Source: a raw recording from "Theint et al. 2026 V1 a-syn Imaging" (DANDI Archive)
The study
Thy1-jRGECO1a mice were injected in primary visual cortex (V1) with either alpha-synuclein pre-formed fibrils, which seed aggregates like those of Lewy body dementias, or a control solution, and imaged awake through a cranial window over the following months. The authors ask how cortical alpha-synuclein pathology affects spontaneous and visually evoked neuronal activity.

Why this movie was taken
It is one of many recordings across mice and months; this one samples spontaneous activity, 5 months after injection, in an awake head-fixed mouse facing a black screen. The file does not say which injection the mouse got. Upper layers of V1. Left: jRGECO1a fluorescence, a red calcium indicator that brightens in neurons and their processes when they fire; it does not report aggregates. Right: same field, rise above each pixel's 30th percentile (dF/F, black 0%, white +60%); faint flickering grain is photon noise. Pixels 1.1 µm, each panel about 410 µm wide. The clip is 59.6 s from a longer recording (raw frames 2095-2694 of 3000, 10 Hz), 4 averaged per frame (0.4 s), so fast events are blurred. Rigidly aligned; motion in depth remains. No stimulus. The picture may be rotated or mirrored.

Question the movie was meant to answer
Which neurons or processes, if any, show spontaneous calcium rises, where, how often, and how synchronously?

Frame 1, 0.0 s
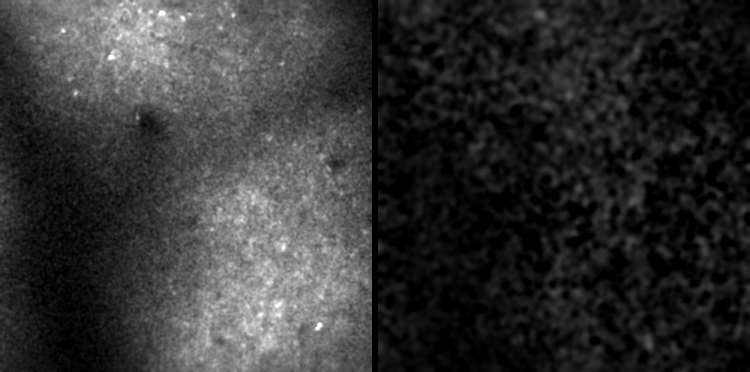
Excitatory neurons of upper V1 carry jRGECO1a here, and their firing opens voltage-gated calcium channels, so calcium enters and the indicator brightens, then fades quickly: in V1 of Thy1-jRGECO1a mice its half-decay is about 110-180 ms (PMC6181368). Even facing a black screen, an awake mouse's V1 is driven by recurrent input, thalamus and arousal signals. In mouse somatosensory cortex, alpha-synuclein pathology seeded by fibrils raised spontaneous activity and synchrony in layer 2/3 (PMC8643497). This mouse's injection is unknown, so its activity alone cannot be assigned to pathology.

Most of the resting signal comes from neuropil, the dense mesh of dendrites and axons, which forms two granular territories. Few cell bodies can be recognised, but that does not rule them out: the indicator is kept out of the nucleus and is dim at rest, so quiet somata can blend into the mesh. The plane probably lies in upper layer 2 or at its border with layer 1. Blood vessels at the surface probably cast the broad dark bands, and the small dark holes could be vessels in cross-section or unlabelled somata. Steady bright puncta, a few micrometres wide, may be indicator held in lysosomes, where it is known to accumulate in these mice (PMC6181368), or boutons or dendrite segments; only a calcium transient would show which structures are active.

No soma, dendrite or local group stands out at this moment: dF/F shows faint grain across both territories.

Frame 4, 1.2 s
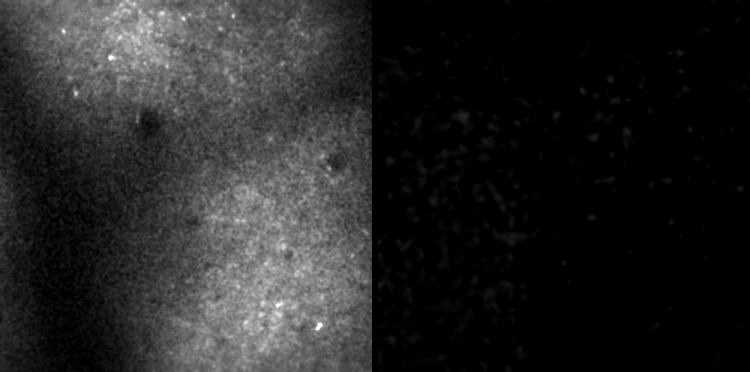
The cortex moves in depth here, and no neuron can be said to have fired. The evidence is anatomical: at 0.4 and 0.8 s a cluster of puncta in the lower territory blurs away while the brightest punctum beside it stays, and by 1.2 s the cluster is back and thin, straight processes, probably dendrites or axons, are visible. Calcium changes alone would not remove and restore a group of structures like this. Small posture or limb movements commonly displace the brain in awake mice, though the animal's behaviour is not shown.

The indicator signal then drops by about 7% in both territories between 0.8 and 1.2 s, falling below its 30th-percentile level over much of the field. The vessel shadow dims as well, so the fall is field-wide. Movement may cause it, but calcium clearing from the neuropil after a lull in shared input would be fast enough too, and this indicator alone cannot separate them. The few remaining dF/F specks and a faint short line are too weak and brief to count as transients.

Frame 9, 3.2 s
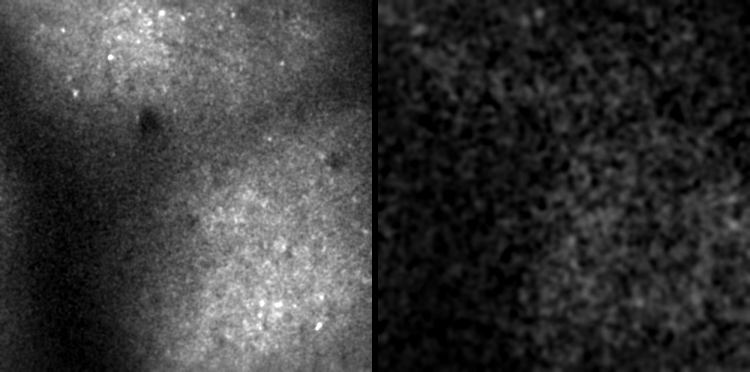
One small neuronal structure in the lower territory probably fires here, the first strong calcium rise of the clip. By 1.6 s a small existing punctum swells into a spot about 10 µm across and reaches the top of the dF/F scale; it is dimmer at 2.0 s and has faded by 2.4 s. A rise within one frame and decay over less than a second fit jRGECO1a following a brief spike burst. Ten micrometres is wide for a bouton and suits a small cell body, with a thick apical dendrite as the alternative. The cortex had moved in depth just before, so refocusing may add to the rise, but the neighbouring puncta change far less.

From 2.4 to 3.2 s the signal then rises diffusely across the neuropil, by about 11-12% and most strongly above baseline in the lower territory, while the puncta keep their arrangement. Many dendrites and axons probably receive shared input, perhaps linked to arousal, though a field-wide brightness change from movement cannot be excluded.

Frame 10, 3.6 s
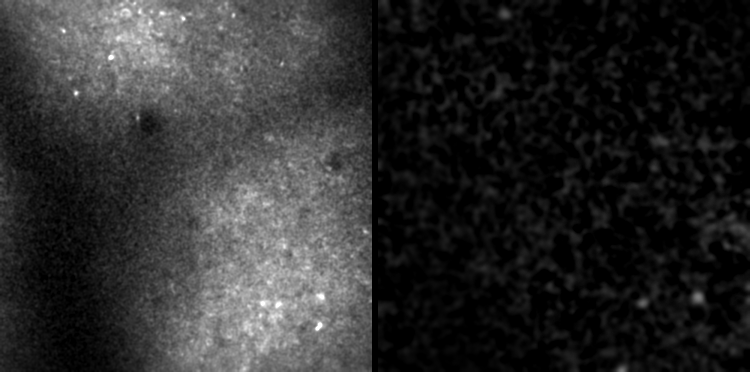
The neuropil returns almost to baseline, as expected if the shared input behind the 2.4-3.2 s rise has stopped. Brightness falls by 5-7% within one 0.4 s frame, leaving only a faint patch in the lower territory. That speed fits calcium clearance reported by this indicator, whose half-decay in Thy1-jRGECO1a mice is near 150 ms (PMC6181368). Most of the anatomy is as alike in the two frames as in any neighbouring pair, so a large depth shift is not evident, although a ring-like profile in the lower territory shrinks to a smaller spot and a smaller movement remains possible.

Two sites in the lower territory now stand above baseline, about 60 µm apart. Both lie where bright puncta were already present, and one seems slightly displaced, so refocusing could account for them. A brief calcium rise in small neuronal structures remains possible, but two sites in one frame are not yet evidence of coordinated firing.

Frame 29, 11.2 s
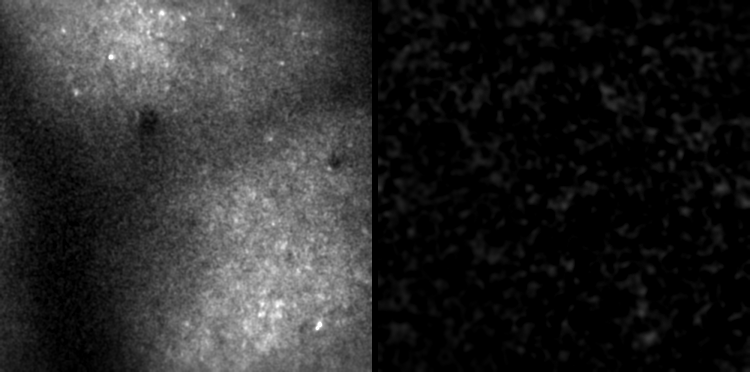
Two small neuronal structures fire strongly in turn, one repeatedly. In the upper territory, at the edge of the field, tissue around an existing punctum rises at 4.8-5.6 s, again from 7.2 s, peaks near the top of the dF/F scale at 8.4 s and falls away by about 10 s. Separate peaks over five seconds need repeated firing, because this indicator clears in a fraction of a second. The steady punctum may be lysosomal indicator inside the same cell.

In the lower territory a spot about 8-9 µm across reaches the top of the scale at 10.0 s, is about half as strong at 10.4 s and has gone by 10.8 s. A small cell body or thick apical dendrite fits best; refocusing is less likely because the surrounding anatomy barely changes.

Another upper site, about 100 µm from the edge site, rises at 6.8-7.2 s and overlaps with it at 7.2 s. A site beside the brightest lower punctum rises only at 9.2 s. One coincidence does not establish synchrony.

The neuropil fluctuates faintly and is near baseline by 11.2 s, so activity here looks sparse and local.

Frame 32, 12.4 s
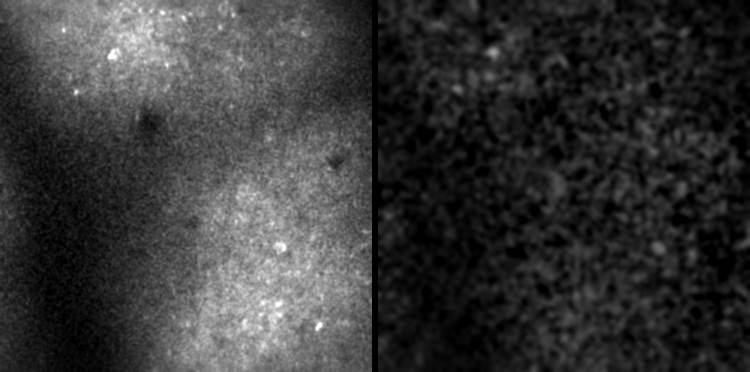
The neuropil brightens by 7-8% between 11.2 and 12.4 s, about equally in both territories, and this may combine shared input with movement in depth. Shared synaptic drive to many dendrites and axons, perhaps tied to arousal, would raise calcium broadly. The vessel shadow brightens by as large a fraction, however, and the anatomy differs from its usual appearance at 11.6 s, so it is not clear evidence of a population calcium event.

Two local sites stand out at 12.4 s. In the lower territory a profile becomes a bright ring about 10 µm across, and in the upper territory an existing punctum broadens. jRGECO1a in these mice carries a nuclear export signal (PMC6181368), so a ring of this size fits the cytoplasm of a small soma around a dark nucleus. Its brightening could be firing or a better-centred focus, and the coincidence of the two sites is therefore weak evidence of synchrony. A ring-like profile at the same place also accompanied the diffuse rise at 3.2 s.

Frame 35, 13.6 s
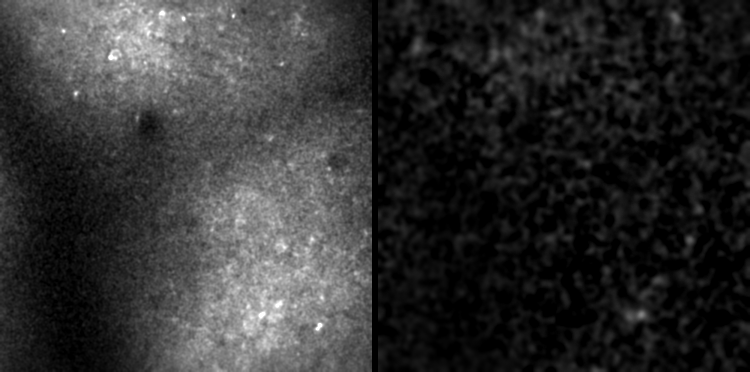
The lower-territory structure that fired at 10.0 s probably fires again. At 13.2 s the same spot reaches near the top of the dF/F scale, having been absent at 12.8 s, and only a weak remnant persists at 13.6 s. That fast rise and fall fits a brief calcium influx, and its return after about three seconds marks a repeatedly active cell or dendrite.

About 100 µm away, the site that fired at 1.6 s is modestly raised at both 13.2 and 13.6 s. It could be a weaker, longer calcium rise or a focus change, so the overlap does not show coordinated firing.

The cortex is away from its usual depth around 12.8 s, and the lower ring shrinks to a small spot by 13.2 s while an upper punctum becomes ring-like at 13.6 s. Hollow outlines that come and go fit small somata whose cytoplasm brightens or moves through focus around an indicator-poor nucleus. The lower neuropil's diffuse rise, steady to 13.2 s, has largely subsided by 13.6 s.

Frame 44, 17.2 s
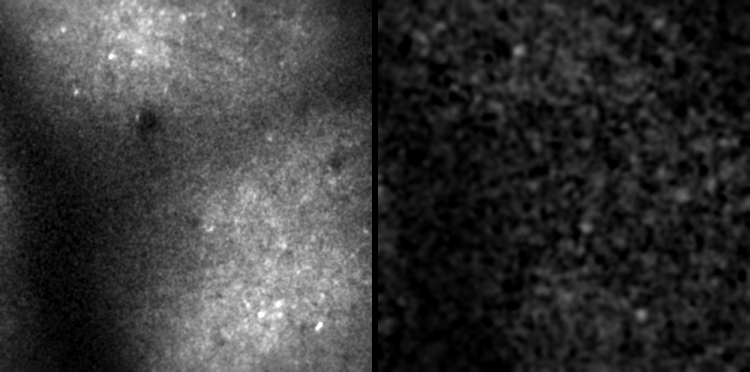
A small neuronal structure in the upper territory fires here, giving one of the clip's clearest calcium transients. A spot near the large dark hole is absent at 14.8 s, reaches the top of the dF/F scale at 15.2 s, stays strong at 15.6 s, is dimmer at 16.0 s and has gone by 16.8 s. With a half-decay near 150 ms in these mice (PMC6181368), one short burst would have faded sooner, so firing probably continued for most of a second. A weaker spot about 20 µm away, the site that rose at 7.2 s, rises with it and may be a neighbouring cell or part of the same arbor.

Two lower-territory sites, over 200 µm away, are also raised at 15.2 s. One is brief. The other is the site that fired at 1.6 s; it is raised at 14.8 and 15.2 s and again at 17.2 s, so it is repeatedly active or shifting in depth. Their overlap is weak evidence of synchrony.

The neuropil dips at 14.0-14.4 s, jumps by about 7% at 14.8 s and is raised again by 17.2 s. Shared input could produce such swings, with movement as a rival.

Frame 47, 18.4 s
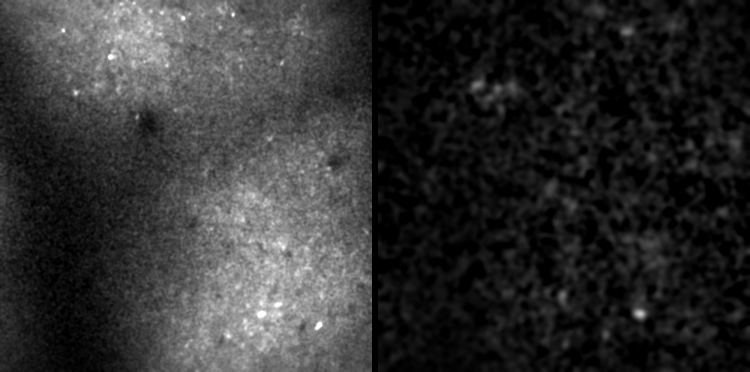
Two sites that have been active before fire together, far apart. The lower-territory site of the 1.6 s event, weakly raised at 17.2 s, climbs through 17.6 s to the top of the dF/F scale at 18.0 s and is still strong at 18.4 s. In the upper territory, the soft-edged spot about 70 µm from the large dark hole, which rose at 7.2 and 15.2 s, is absent at 17.6 s, peaks at 18.0 s and by 18.4 s leaves a weak cluster about 40 µm long. That cluster includes the site of the 15.2 s transient, so it is probably a few neighbouring structures with weak calcium rather than one process.

Accumulating calcium from repeated firing could explain the lower ramp. Movement is a real rival, because the anatomy is displaced at 18.0 s and a punctum about 20 µm away dims and partly recovers. The two peaks lie about 300 µm apart, and this single overlap does not establish synchrony.

The diffuse neuropil signal falls by about 3-4% between 17.6 and 18.0 s, while small holes and puncta sharpen, so a depth shift may contribute.

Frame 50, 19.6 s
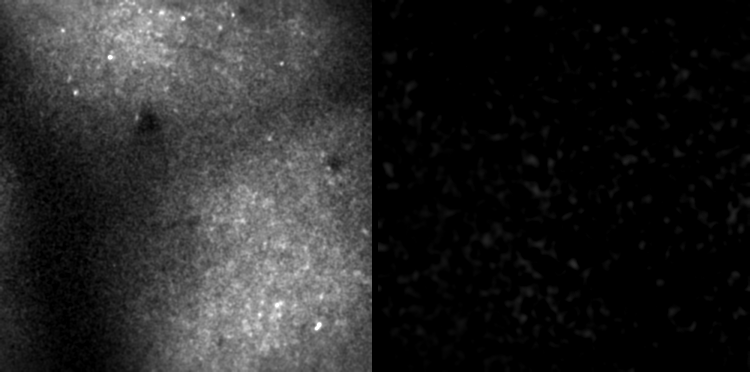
The neuropil falls to one of its quietest levels, in steps from 18.4 to 19.6 s, until both territories lie about 5-6% below their typical brightness. Waning shared input, with calcium clearing from dendrites and axons, could do this. Movement is not clearly the cause, because the overall anatomy stays alike across these frames, but the indicator alone cannot settle it.

The lower-territory site loses most of its rise by 18.8 s and is inconspicuous by 19.2 s, while its bright neighbour persists. That decay fits calcium clearance once firing stops, although the tissue had just returned from the displaced depth at 18.0 s, so refocusing may have added to the earlier ramp. The upper cluster has also gone by 18.8 s.

At 19.2 s two upper-territory sites about 80 µm apart rise weakly together, then subside. One is a punctum that also sharpens and remains visible at 19.6 s, so refocusing could explain it. Neither is a secure transient, and no population event appears.

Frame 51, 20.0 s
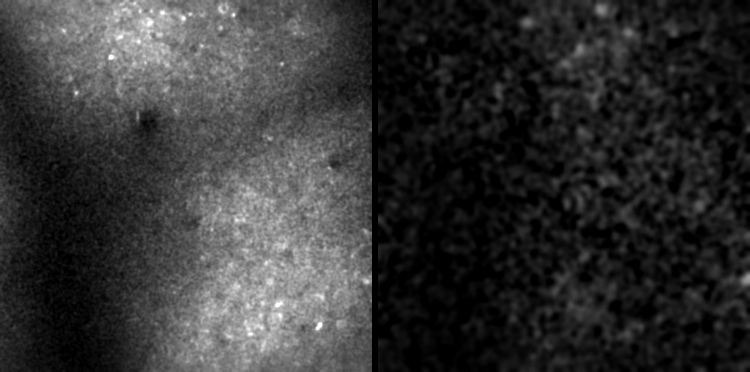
The neuropil brightens by about 9-10% across both territories within one 0.4 s frame, reversing the quiet spell that ended at 19.6 s. Renewed shared input to many dendrites and axons is a good candidate, since calcium influx is that fast and the anatomy as a whole does not change more than between other neighbouring frames. A field-wide brightness change from movement cannot be excluded, and dF/F stays far below the top of its scale.

At the far edge of the upper territory a ring about 10 µm across appears and forms one of the brightest dF/F spots. Its size and dark centre fit a small soma with cytoplasmic indicator around the nucleus, probably brightened by firing, although a punctum beneath it dims and local refocusing is possible.

A structure at the outer edge of the lower territory shows the strongest local rise. It may be carrying calcium, but it lies at the field border, where motion readily brings structures into view, so its decay will be needed to judge it.

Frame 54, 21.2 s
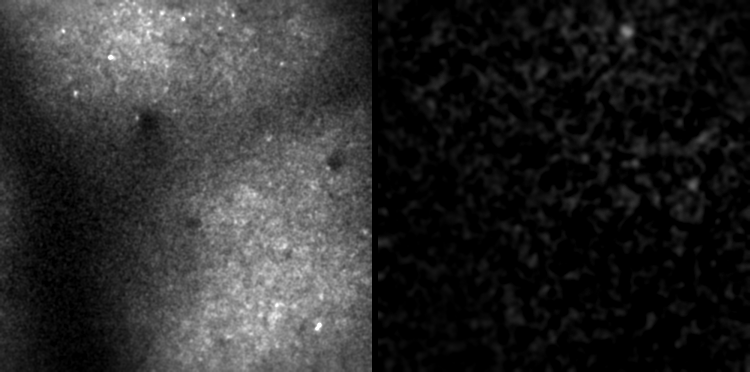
The upper-territory structure that fired at 15.2 s fires again at 20.4 s, near the large dark hole. It reaches about two-thirds of the dF/F scale for one frame and is gone by 20.8 s, in the raw image as a small ring-like outline, which suits a soma. A lower-territory site near the field border rises with it. They are widely separated and coincide with the diffuse peak, so shared drive is possible, but one overlap does not establish synchrony.

The neuropil brightens a little more by 20.4 s, then falls to near baseline by 21.2 s. The far-edge ring stays through 20.4 s and has gone by 20.8 s, so it may have risen and cleared with the same drive. Small holes in the lower territory also sharpen, so depth movement probably contributes.

Against that decline, another upper site is weakly raised from 20.0 s and clearest at 21.2 s. A group of lower-territory sites within about 30 µm also stays raised: a diffuse cluster at 20.4 s, a sharp spot at 20.8 s, a weaker neighbour at 21.2 s. The outer-edge structure has faded by 20.4 s, fast enough for a calcium event but equally for motion.

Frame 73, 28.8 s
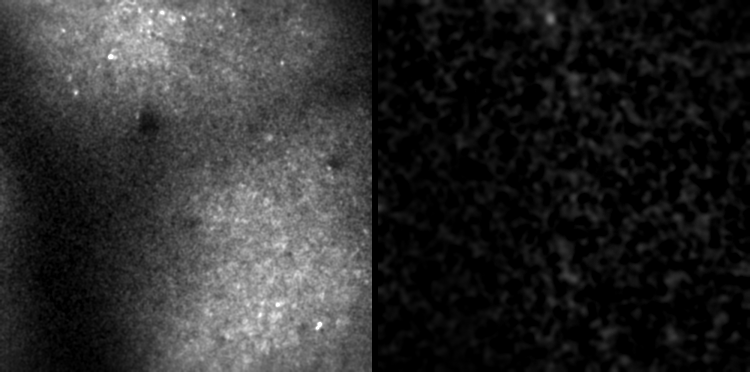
Individual neurons or dendrites keep firing in turn while the network stays quiet, with no population event in these 7.6 s. The most repeatable is a site about 20 µm from the brightest lower punctum, which rises at 22.0 s to about two-thirds of the dF/F scale, is weaker at 22.4 s and rises again at 27.2-27.6 s. In the raw image it first shows as a small hollow outline, as a soma would.

Elsewhere in the lower territory, a soft spot brightens at 22.4 s and is gone by 23.6 s, when the site about 35 µm away that rose at 20.4 s is active again after starting at 23.2 s. At 27.6 s two further lower sites, roughly 90-140 µm from the repeating one, rise with it, and all have faded by 28.8 s. This hints at shared input.

In the upper territory, a site weakly raised at 17.2 s fires clearly at 23.2 s. The edge site that peaked at 8.4 s rises again at 26.0 s and remains raised at 26.4 s. A rise at 23.6 s lies beside another bright structure, where refocusing is harder to exclude. Only one weak upper site remains at 28.8 s.

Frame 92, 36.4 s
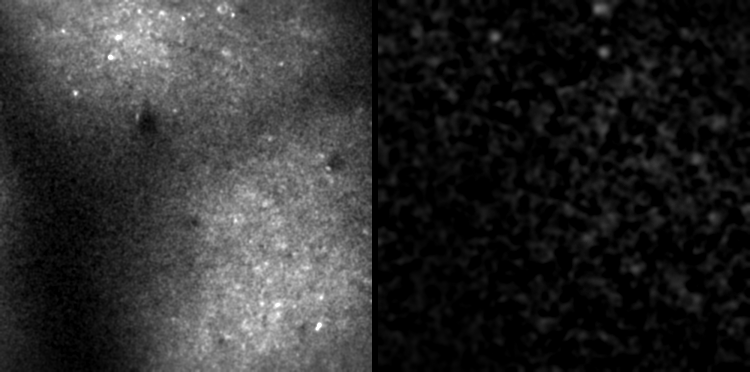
Several sites fire singly or in pairs against a mostly quiet network. The upper edge site that peaked at 8.4 s rises again at 30.0-30.4 s and at 34.0-34.4 s, so it fires in recurring bouts. A lower site raised at 27.6 s rises again at 31.6 s.

Two lower-territory structures about 65 µm apart probably fire together at 32.8 s, and both are gone by 33.2 s. The stronger lies at the field border, which makes it less secure. An upper site almost 400 µm away rises in the same frame, next to an existing punctum. Another lower site fires at 33.6 s.

The neuropil reaches its low at 33.2 s, about 4-5% below typical, and rebounds by 5-6% at 33.6 s, perhaps as shared input resumes, without a strong population event.

By 36.4 s three upper sites rise together: the far-edge ring seen at 20.0 s, a soft spot about 50 µm away and a third site in the same territory. The anatomy is unusually stable through this stretch, so firing in a few neighbouring cells is plausible, although all three rises are weak.

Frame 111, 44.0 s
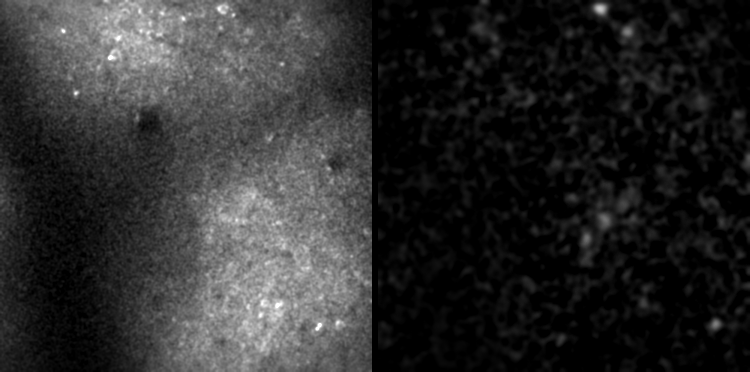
The clip's most coordinated moment comes at 43.2-44.0 s, when about nine sites in both territories are raised at once, more than expected if they fired independently. The lower site of the 1.6 and 18.0 s events, intermittently raised from 39.2 s, climbs at 42.8 s, peaks near the top of the dF/F scale at 43.2 s and is weak by 43.6 s. The site near the brightest punctum, an oblique string of lower spots and an upper ring about 10 µm wide rise over 43.2-43.6 s. The far-edge ring is raised from 42.0 s and peaks at 44.0 s. These rings fit small somata around indicator-poor nuclei. The neuropil, which jumps by 6-8% at 42.8 s, is subsiding by then, so a brief shared input that recruits scattered cells is plausible.

Earlier, one lower structure gives an isolated transient: absent at 38.8 s, it reaches about 80% of the dF/F scale at 39.2-39.6 s, is weaker at 40.0 s and does not return. The site that fired at 10.0 s rises again, less strongly, at 38.0 s, and an upper site rises at 36.8-37.6 s.

The cortex is displaced in depth on and off between about 39 and 42 s, which may add to the early part of the ramp, but by 43.2-43.6 s the anatomy is back to its usual appearance.

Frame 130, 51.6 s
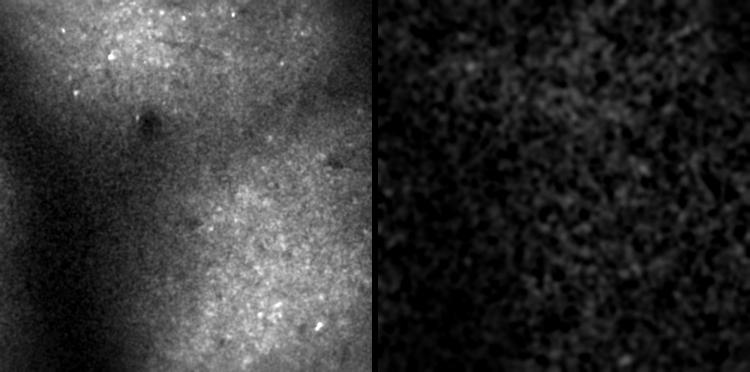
The lower site that fired at 1.6, 18.0 and 43.2 s produces its longest calcium rise. It is inconspicuous at 48.0 s, reaches the top of the dF/F scale at 49.2-49.6 s, dips, brightens again at 50.8 s and is back to baseline by 51.6 s. In these mice the indicator's half-decay is near 150 ms (PMC6181368), so a rise lasting about 1.6 s with a second peak means repeated firing rather than slow clearance from one burst. The cortex is displaced in depth at 49.2-49.6 s, which may add to the first peak, but the site is still bright at 50.8 s with the anatomy back to normal.

Two other recurrent sites rise with it at 49.2 s: the one near the brightest punctum and, about 300 µm away, the upper structure that fired at 15.2 and 20.4 s. The neuropil is low then, so any coordination involves few cells.

A lone lower site fires at 44.8 s. The 44.0 s string has faded by 45.2 s, when the site near the brightest punctum is still weakly raised. At 51.6 s the neuropil rises weakly across both territories, perhaps from shared input or movement.

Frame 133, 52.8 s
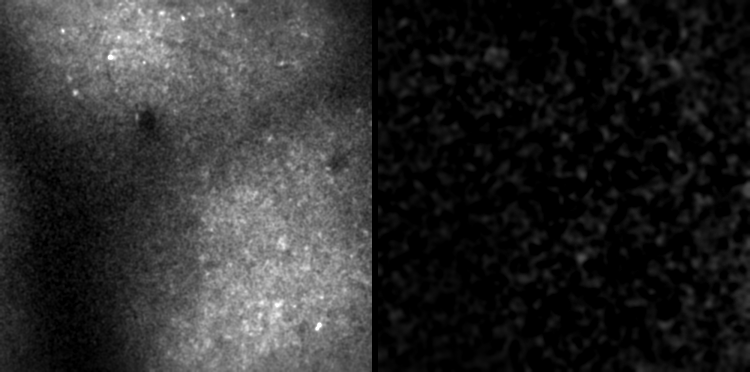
A small neuronal structure in the upper territory probably fires at 52.4 s, while the surrounding mesh of dendrites and axons grows quieter. A soft spot about 11 µm wide, 15-20 µm from an existing punctum, is faint at 52.0 s, stands well above baseline at 52.4 s and leaves only a faint arc by 52.8 s. Brief calcium entry and clearance in a small soma or dendrite fits. The anatomy as a whole is at its usual depth in that frame, which weakens refocusing as the cause, although a thin streak remains beside the punctum.

A weaker lower-territory site, roughly 235 µm away, rises in the same frame and lingers faintly at 52.8 s. That single overlap does not establish synchrony.

The neuropil's weak rise at 51.6 s subsides in steps. Calcium clearance after shared input could explain it, and a small depth movement may contribute, since one lower punctum is lost. No population event appears.

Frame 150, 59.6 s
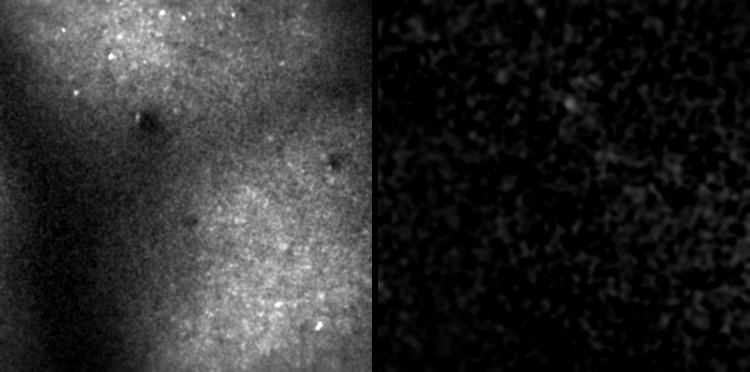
Mostly familiar sites keep firing, singly or in small groups, to the end of the clip. The lower site of the 1.6, 18.0, 43.2 and 49.2 s events is dim at 52.8 s, brightens to over half the dF/F scale at 54.0 s and is gone by 55.2 s, when another appears roughly 45 µm away. The site that fired at 10.0 and 13.2 s is weakly raised at 58.4 s.

A site at the lower territory's inner edge, faintly raised at 52.8 s, rises again at 55.2, 56.0 and 56.8-57.2 s. With an indicator this fast, repeated firing explains it better than slow clearance. Another, near the small hole, rises at 56.8-57.2 s. At 58.4 s a weak patch tens of micrometres wide brightens nearby and fades by 59.6 s, perhaps local shared input.

In the upper territory, a ring joined to a steady bright punctum and a soft spot about 50 µm away rise together at 55.2 and 57.2 s but not at 56.0 s. The ring is about 10 µm wide, as a small soma would be, and the punctum stays put, so two neighbouring cells firing together twice is plausible, with local refocusing as the rival.

The clip ends quiet, with one weak upper site and no secure population event.

